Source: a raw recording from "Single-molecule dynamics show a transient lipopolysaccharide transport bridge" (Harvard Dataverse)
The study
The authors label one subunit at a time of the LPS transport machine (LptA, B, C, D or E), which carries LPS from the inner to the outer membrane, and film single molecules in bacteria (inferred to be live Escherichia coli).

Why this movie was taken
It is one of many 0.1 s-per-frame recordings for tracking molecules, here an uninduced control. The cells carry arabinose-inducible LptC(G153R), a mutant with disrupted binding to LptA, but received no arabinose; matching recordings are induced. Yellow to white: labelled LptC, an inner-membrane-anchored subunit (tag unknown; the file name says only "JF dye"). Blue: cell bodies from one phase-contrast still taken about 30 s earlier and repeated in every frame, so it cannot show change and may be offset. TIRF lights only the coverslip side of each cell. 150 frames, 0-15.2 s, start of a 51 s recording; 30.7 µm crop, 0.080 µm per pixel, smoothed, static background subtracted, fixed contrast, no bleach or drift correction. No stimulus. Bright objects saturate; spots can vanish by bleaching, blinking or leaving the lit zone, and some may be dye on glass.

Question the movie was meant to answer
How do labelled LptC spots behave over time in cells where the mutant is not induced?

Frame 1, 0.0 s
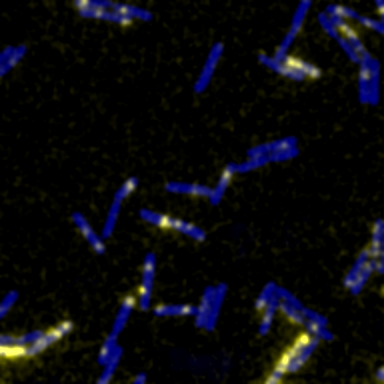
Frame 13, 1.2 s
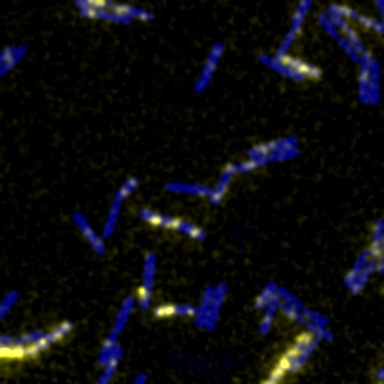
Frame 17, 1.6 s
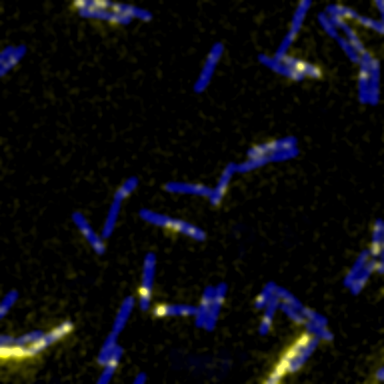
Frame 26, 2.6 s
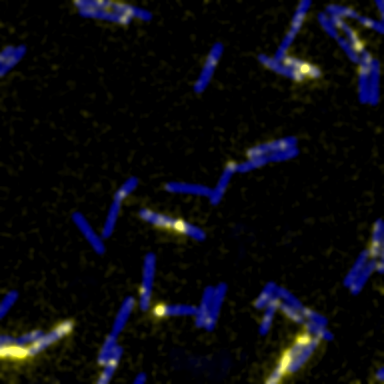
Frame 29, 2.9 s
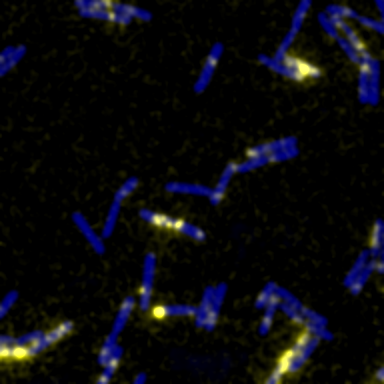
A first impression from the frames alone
Held spots disappear faster than the field bleaches. The summary reports total light falling only about a fifth in 15 s. If that were simple exponential bleaching, the mean dye lifetime would be roughly 70 s (calculated). Individual held spots vanish after about 0.8-8 s. Even doubling bleaching for a molecule kept in the lit layer, most abrupt losses should not be bleaching. Inference: they include undocking into a fast, motion-blurred state, dark-state blinking, or escape to the unlit face. The losses the notes call uninformative may therefore carry release information. Exchange of fresh copies from the unlit side, and the static-background subtraction, could hide true bleaching.

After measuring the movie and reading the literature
Most short LptC holds look like drifting
In living bacteria, spots of the transport protein LptC seldom stay in place for long and their holds end sooner than the field's light fades, but most holds are as short as slow drifting alone would give, and why the few longer ones end could not be settled.

The test that would decide this, fixed cells or several laser powers, cannot be run here. Bleaching, blinking and release are therefore not separated, and only one of the reader's three named losses is clean.

LptC is anchored in the inner membrane and can drift or be held where it joins the LPS transport bridge. The reader saw held spots end in seconds while the field lost a fifth of its light in 15 s. Both numbers hold: light falls to 0.83 here and 0.76-0.86 in five other movies, and the median hold is 0.6 s in all six. Artificial emitters that never go out are held far longer, so tracking alone is not the cause.

But a short hold need not be a docked state. Simulated plain diffusion with the measured steps gives the same median, and 1146 of 2023 ends are the same track stepping out of its circle. Long holds differ: 46 of at least two seconds were seen where diffusion gives about one. They could be bound LptC, very slow LptC or stuck dye.

The small-rod spot goes out in one step at 8.2 s, with a spot back in that rod about one second later. The isolated and linking cells show dimming among, or followed by, other spots.

Clean losses are few: 6 of 68 dim-site holds of at least one second. A test with injected losses recognised only 78 of 169, which raises the rate to about 0.19 per second, 0.07 to 0.41. Inferred bleaching in the lit layer is 0.03-0.06. An excess is likely but rests on six events and an assumed lit fraction; the uncorrected rate, 0.037, shows none.

The haze rise expected from release nearby was absent at 48 clean losses (-0.57, -1.17 to -0.01), where a synthetic release gives about 1.1. A broader test was mostly uninformative and rose in one induced movie, and slow releases are removed by selection.

Excerpting matters. Each movie is 15 s of a longer recording, in a spot-rich crop, smoothed, background-subtracted and clipped. Long holds are cut off, saturated cells hide decay, 0.1 s exposures blur fast molecules, and crowding hides losses. These can shift the rates; they do not explain the injected-emitter contrast.

The source could not be opened; its title already reports a transient bridge. The nearest paper opened, PMC5305214, makes the comparison with a proper bleaching control.

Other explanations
1. Undocking into a blurred state inside the lit zone as the main cause of clean losses: about 10%. Haze test, 48 clean losses of holds of at least 0.5 s in six movies: change in surrounding cell light, as a fraction of the lost light, -0.57 [-1.17 to -0.01] against matched control times; outer ring -0.36 [-1.05 to 0.27]; wider area -1.05 [-2.08 to -0.11]. Synthetic full redistribution is recovered at 1.12 (0.66-1.64). Measurements the other way: the broader test on all track ends was mostly uninformative, with 0.96 [-0.19 to 2.67] at dim main-movie sites and a rise of 2.61 [0.73 to 6.04] in one induced movie. In the small rod the background-corrected rest of the cell may have risen by part of the lost light (my arithmetic on a check, small against the frame noise). The selection removes slow releases, and the negative values suggest whole-cell dips.

2. Bleaching alone explains clean losses: about 30%. For: the raw 0.037 /s is within the inferred lit-layer range; the small-rod loss is one step. Against: corrected rate about 0.19 /s [0.07-0.41].

3. Blinking as a substantial contributor: about 25%. For: an off-on immobile spot in another uninduced movie (x270,y178) and later detections at the site for 6 of 15 clean losses of holds of at least 0.8 s. Against: fresh arrivals look the same.

4. Departure to the unlit face as a contributor: about 40%. It fits missing haze and the return in the rod; untested.

5. Tracking or threshold artefact: about 5% for bright spots (false clean losses 0-0.008 /s), more for dim ones (false ends up to 0.43 /s).

These can act together, so they do not sum to one.

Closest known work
Nearest paper opened: PMC5305214 (selected passages). It compares replisome-complex lifetimes in B. subtilis and E. coli with bleaching measured by imaging with no delay between frames. Same: separating bleaching from dissociation in bacteria. Different: another machine, with the control that is missing here. What is left as new: only the numbers for LptC in these six excerpts.
PMC10842706 (source; tried, could not be opened): same data; its title reports a transient bridge; its bleaching control is unknown to me.
PMC9926182 (opened, passages): histone H3 with JF646-HaloTag in yeast; slow imaging for residence time and fast for diffusion; different protein and organism.
PMC6614839 (opened, passages): dwell of Rep at the E. coli replication fork from consecutive co-localised frames; not a membrane protein.
PMC4454023 (abstract only): CREB dissociation rates in living cells.
PMC11458178 (opened, passages): cites the source paper; no spot lifetimes in the passages read.

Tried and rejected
- Nearness of a later spot as proof of motion: injected true losses also have a spot nearby in 91 of 169 cases, so this was demoted to weak support.
- Raw clean-vanish rate as proof of bleaching: it equals the inferred lit-layer rate, but sensitivity is low, so this was withdrawn.
- The first sensitivities used a different site rule; re-measured under the same rule in a check.
- Short median hold as a sign of release: plain diffusion gives it too.
- Haze test over all track ends: too wide, with one movie showing a rise; replaced by clean losses with controls, uncorrected value -0.62 [-1.18 to -0.11].
- Immobile spots as bleach standards: some last 15 s, others step off or blink, copy number unknown.
- First kymographs used misplaced lines, redone in a check. Repeated frames: none.

